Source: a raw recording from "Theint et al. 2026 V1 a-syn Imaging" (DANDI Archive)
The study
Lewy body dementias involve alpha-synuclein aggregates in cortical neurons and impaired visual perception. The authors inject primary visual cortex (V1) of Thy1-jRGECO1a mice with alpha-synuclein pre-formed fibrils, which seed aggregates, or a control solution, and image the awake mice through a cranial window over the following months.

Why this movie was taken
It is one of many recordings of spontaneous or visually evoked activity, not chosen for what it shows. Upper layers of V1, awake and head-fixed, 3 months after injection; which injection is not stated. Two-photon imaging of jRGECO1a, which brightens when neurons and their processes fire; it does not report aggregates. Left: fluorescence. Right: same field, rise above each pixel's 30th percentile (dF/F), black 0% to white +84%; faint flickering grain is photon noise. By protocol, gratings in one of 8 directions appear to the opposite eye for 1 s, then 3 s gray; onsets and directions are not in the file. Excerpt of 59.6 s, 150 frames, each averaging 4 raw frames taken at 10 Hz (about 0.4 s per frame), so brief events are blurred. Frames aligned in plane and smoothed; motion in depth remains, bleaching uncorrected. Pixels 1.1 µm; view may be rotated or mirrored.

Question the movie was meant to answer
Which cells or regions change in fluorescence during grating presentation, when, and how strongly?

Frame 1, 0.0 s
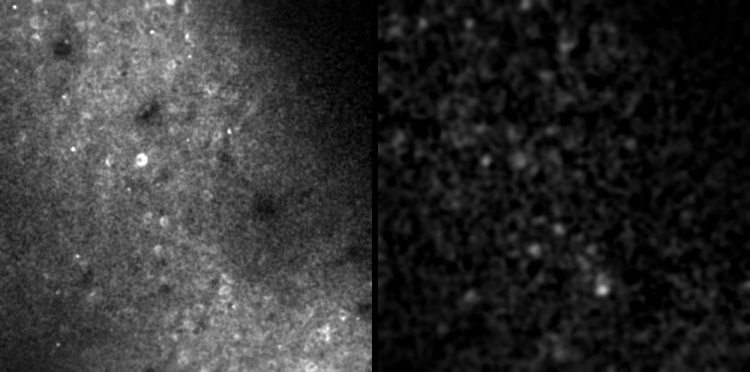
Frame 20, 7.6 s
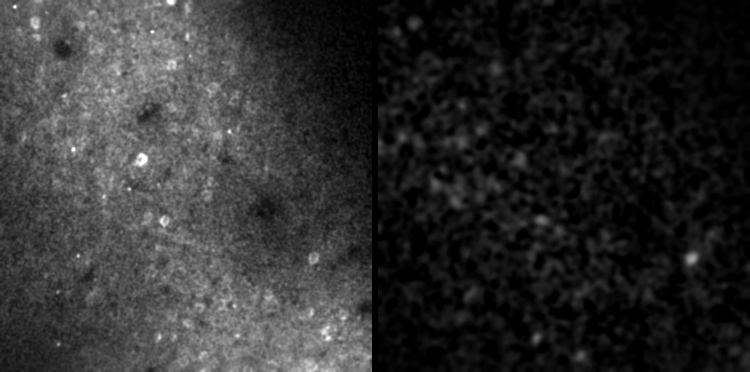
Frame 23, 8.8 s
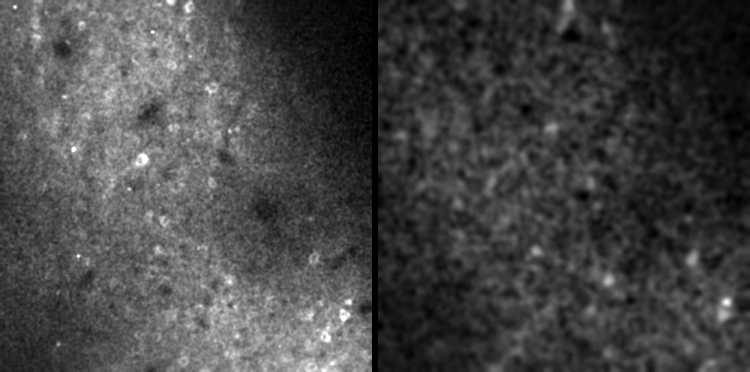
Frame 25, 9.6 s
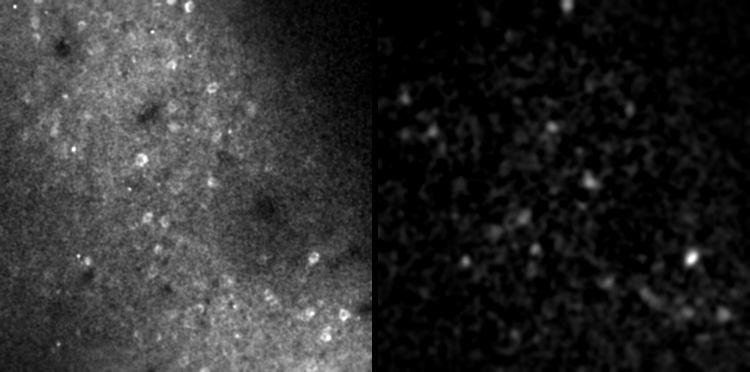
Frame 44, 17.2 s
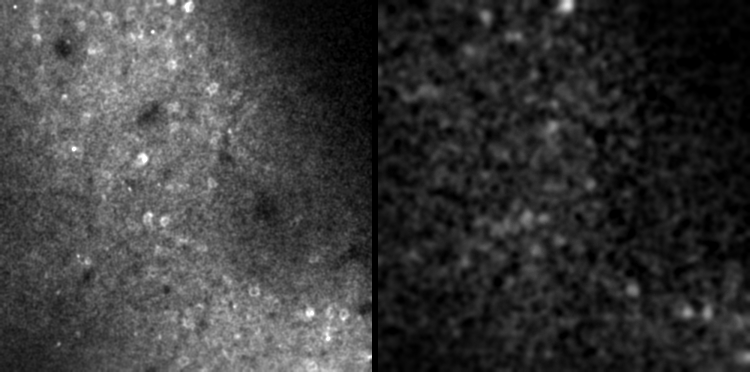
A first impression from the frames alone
Top-edge neuron answers eight consecutive probable gratings, then stops. Notes and summary: this neuron rose by at least 40% after each of the first eight flank steps (0.4 to 28.8 s) and rarely after later ones. With 8 grating directions, many V1 pyramidal neurons should skip some trials. Eight hits in a row suggest broad tuning, an onset or luminance response, or arousal drive; the later loss could be adaptation or novelty decay. Cause is inferred. The cell lies at the image edge and a depth shift is possible near 31 s, so leaving the plane is the main rival.

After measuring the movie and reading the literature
A V1 neuron falls silent amid field-wide change
One mouse visual-cortex neuron brightened in 8 of 8 probable grating periods and then clearly in at most 1 of 7, stopping at about 33 s just as 23 to 25 of 335 active spots across the field stopped and 34 started, so the loss is not one cell adapting alone, but whether the brain's activity or the depth of focus changed is not settled.

Two things needed to judge this cell cannot be tested here: the focal depth and the animal's behaviour. With that said, the reader's observation stands. The neuron, a soma just inside the top edge, brightens in 8 of 8 windows of an inferred 4 s grating clock, by 44-88% above its later rest, and then by 4-18% in seven. Measured from the level just before each window, two early responses are below 40%.

Adaptation is a poor account. The excerpt begins 60 s into the recording, so these were not the first gratings, and the eighth response is as strong as earlier ones while the ninth is missing.

Nor was the cell alone. At about 33 s, 23-25 of 335 active spots stopped and 34 began, while 12 carried on. Rotating traces independently almost never gives so many (99.9% limits 16 and 27). A third pattern follows at about 46 s. The field keeps its 4 s rhythm, so visual drive probably continued. The limits matter: trial-locked response size alone shows no significant split, and of eight strong early responders four gave nothing in the middle epoch while four kept one or two of four responses.

Did the brain change its activity, or the microscope its plane? A last test counts for the plane: among nine visible but inactive somata, eight look less alike across the switch than within the early period (0.981 to 0.958), and 32 of 49 weakly active ones agree. Six of seven vessels also differ slightly, and pixels away from active cells step at 33 and 46 s. Against it, the target's own resting patch is nearly identical (0.989 vs 0.991), puncta keep their mean brightness, and inactive rings keep their strength (0.983). Somata are reported to change relatively little with shifts of a few microns, which makes a full loss of large transients hard to explain. Neuropil activity might alter the patches too. I put real activity at 55%, depth at 40%.

Other movies do not settle it: 0 of 5 show the single-cell pattern, 4 of 4 other grating movies lack the swap, and a same-mouse spontaneous movie has a weaker one with strong motion. State-dependent change in V1 representations is known (PMC9481246; PMC5030095). New, at most, are the sharp edges and near-exclusive sets, in one minute of one mouse. The source preprint could not be opened. Treatment is unknown, so nothing follows about alpha-synuclein. A z-stack, the grating log and pupil or running records would decide.

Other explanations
1. Small axial shift, about 40%. Evidence for: inactive rings change in 8 of 9 and 32 of 49, 6 of 7 vessels slightly, static-pixel step at 33 and 46 s. Static split contrast 0.011 here, at most 0.009 elsewhere: a slim margin. Against: target patch and ring strength hardly change, puncta unchanged on average; PMC7318612 states that somata change relatively little when displaced a few microns, so a small shift should not abolish 44-88% transients in a soma still in view. The inactive rings do not clearly return after 46 s (early-late 0.959; early-middle lower than early-late in 6 of 9, p=0.30), which fits slow drift as well.
2. Stimulus adaptation or novelty decay, about 2%. The clip starts at raw frame 599, 60 s into the recording, so these are not the session's first eight trials; no graded decline (60% at the eighth, 4% at the ninth); others start at the same time.
3. Direction order, about 2%: several periods switch together for 13 s, including between gratings; not testable without the log.
4. In-plane drift, edge loss, bleaching: together under 1%. Residual shift at most 0.4 px; bleaching does not produce simultaneous on and off steps.
5. Alpha-synuclein pathology: not testable; treatment unknown, aggregates not imaged.

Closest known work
Nearest opened: PMC9481246 (passages): V1 population similarity across repeats of a movie falls as pupil and running change. Same: a repeated stimulus is represented by different activity when state changes. Differs: electrophysiology, natural movies, measured behaviour, slower and between-block changes. Also opened: PMC5030095: during visual stimulation 47% of layer 2/3 excitatory neurons are locomotion responsive, and in darkness 10% are inhibited; averages, no sudden swap. PMC10506534: 9.4% of neurons in head-fixed mice respond to saccades, some suppressed; brief saccade-locked responses, not 13 s blocks. PMC7318612: z-motion artefacts, small for somata, serious for synapses. Abstract only: PMC11015011 (onsemble/offsemble), PMC8376248 (ensembles over weeks), PMC13082715 (locomotion and specific stimuli). LEFT AS NEW, if activity: only the sharp edges and largely exclusive on and off sets in one movie of one mouse.

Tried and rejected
Against the population reading: a split scan on trial-locked response size was not significant (maximum mean t 1.04, permutation 95% limit 1.06), so the swap is shown for activity level, not for evoked response per trial. Of 8 ROIs with at least 7 of 8 early hits, 4 had 0 of 4 in the middle trials but 4 kept 1-2 of 4. Only 16 of 31 and 18 of 29 pass the strict criteria twice. On-counts near 33 also occur in the spontaneous movie. My first version called puncta and vessels free of change; on averages only, and 6 of 7 vessels were slightly lower. Whole-field mean in frames chosen by that mean is circular as a bleaching test and was dropped. The depth tests have no positive control of known displacement. One script failed and was rerun. DATA HANDLING: 'first eight' is a product of the excerpt. Four-frame averaging blurs the edges (each 0.4 s) and cannot make a 13 s block. The percentile baseline and clipping alter sizes, not the disappearance. Rigid alignment leaves depth motion, the one route by which imaging could produce it.

